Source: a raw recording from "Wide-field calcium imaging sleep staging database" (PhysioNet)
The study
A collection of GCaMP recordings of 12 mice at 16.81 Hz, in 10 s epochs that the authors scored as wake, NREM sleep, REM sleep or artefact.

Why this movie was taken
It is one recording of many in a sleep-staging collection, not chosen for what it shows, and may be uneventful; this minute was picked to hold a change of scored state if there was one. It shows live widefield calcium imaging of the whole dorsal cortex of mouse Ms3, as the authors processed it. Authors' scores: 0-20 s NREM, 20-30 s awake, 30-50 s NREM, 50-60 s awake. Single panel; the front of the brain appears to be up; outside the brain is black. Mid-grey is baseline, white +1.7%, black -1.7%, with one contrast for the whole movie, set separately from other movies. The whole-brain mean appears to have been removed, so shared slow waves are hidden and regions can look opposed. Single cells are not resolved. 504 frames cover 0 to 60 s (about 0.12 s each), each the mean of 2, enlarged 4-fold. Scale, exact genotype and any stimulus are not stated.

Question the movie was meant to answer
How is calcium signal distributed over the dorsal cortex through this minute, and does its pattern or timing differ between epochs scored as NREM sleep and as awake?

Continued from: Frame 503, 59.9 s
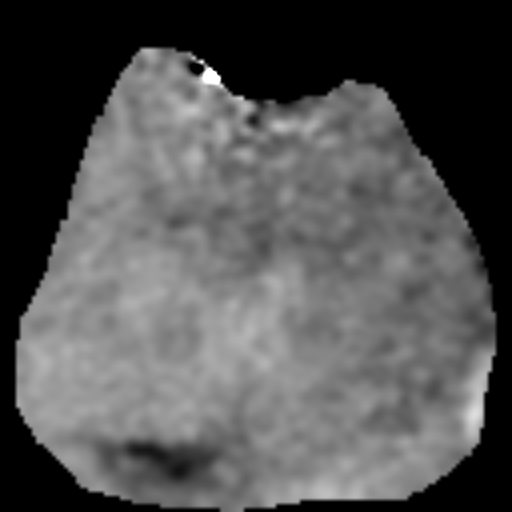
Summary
Cortical neurons excite one another within and between areas, linked across the midline by the callosum and by shared thalamic input, while arousal systems set how strongly they synchronise. GCaMP reports their summed calcium; with the whole-brain mean apparently removed, only regional departures remain. Here one axis, frontal-motor against parietal, somatosensory and first-hemisphere visual cortex, carries about half of the variance. Posterior areas began relatively high (0 s). In NREM-scored sleep, a low passed from lateral to anterolateral to medial motor cortex (7.4-8.9 s), and bilateral posterior lows at 13.3 and 17.0 s recovered from back to front. Posterior lows held for about 3 s each while the mouse was scored awake (20.2-23.1, 24.6-28.1 s) and returned in NREM at 34.0 s; the first hemisphere's visual cortex stayed low throughout 20-36 s. From 38.2 s medial motor cortex stayed relatively low for nearly 14 s, through the strongest split at 49.4-50.5 s, and had nearly recovered by 52.2 s. Weaker motor lows followed at 53 and 56-59 s. Brief lows probably reflect local down states; longer ones, reduced average firing or blood-volume change.

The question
The movie answers partly. It shows the distribution: mostly bilateral front-to-back patterns, with weaker lateral and one-sided ones. It does not show a pattern unique to either state. Motor-high, posterior-low patterns occur in NREM (13.3, 34.0 s) and awake (21.5, 25.4 s), as do motor lows (8.9 and 38.2-50 s; 50-52 and 56-59 s). The first awake epoch kept a motor-high balance almost throughout, but the second began with the opposite one and kept it weakly. The same axis appears in two other recordings of this mouse, with its strongest swing in one of them while scored awake. No boundary brought an abrupt switch, and regional fluctuations faster than 0.5 per second were not consistently stronger in NREM. What does differ is movement-like signal: sharp jumps at the posterior margin were denser awake (12 jump frames in 20 s) than in NREM (7 in 40 s), as expected of a moving mouse. Mean removal hides shared slow waves, the likeliest state difference, and one minute gives only two awake epochs.

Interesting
1. Medial motor cortex stayed relatively low from 38.2 to about 52 s while posterior activity pulsed. The same map, almost exactly, dominates REM-scored sleep in another recording of this mouse, and in other mice such an occipital-high, sensorimotor-low pattern recurs within NREM, often before REM or brief arousals [PMC9653484]. It may therefore be a REM-like network state preceding the arousal at 50 s. Vessel-like detail along its fixed rear border means slow haemodynamics may contribute; blood volume rises strongly in mouse sleep [PMC7758068]. I am confident of the low, unsure of its cause. EEG, EMG, motor-cortex electrodes and a haemoglobin-reflectance channel, with the mean restored, would separate these.

2. Lows moved or recovered in order: lateral, anterolateral, then medial motor cortex (7.4-8.9 s), and visual before parietal before somatosensory cortex (13.5-14.1 s, similarly near 17-18 and 37-38 s). Local slow waves may travel in preferred directions. My confidence is moderate for the back-to-front recovery, low for the motor sequence; phase or optical-flow analysis of unsubtracted data across many events would test it.

3. Visual cortex uncoupled between hemispheres. In one hemisphere it alone stayed low for about 16 s across both states (20-36 s), then rose strongly without its partner at 42.2 and 49.4 s while parietal cortex rose on both sides. Yet both sides brightened together at 13.8 and 37.0 s. The hemispheres may uncouple area by area. I am fairly sure of the asymmetry, not its cause; uneven optics or blood volume could add to it. Bilateral recordings with EEG, EMG and face video, then callosal silencing, could test it.

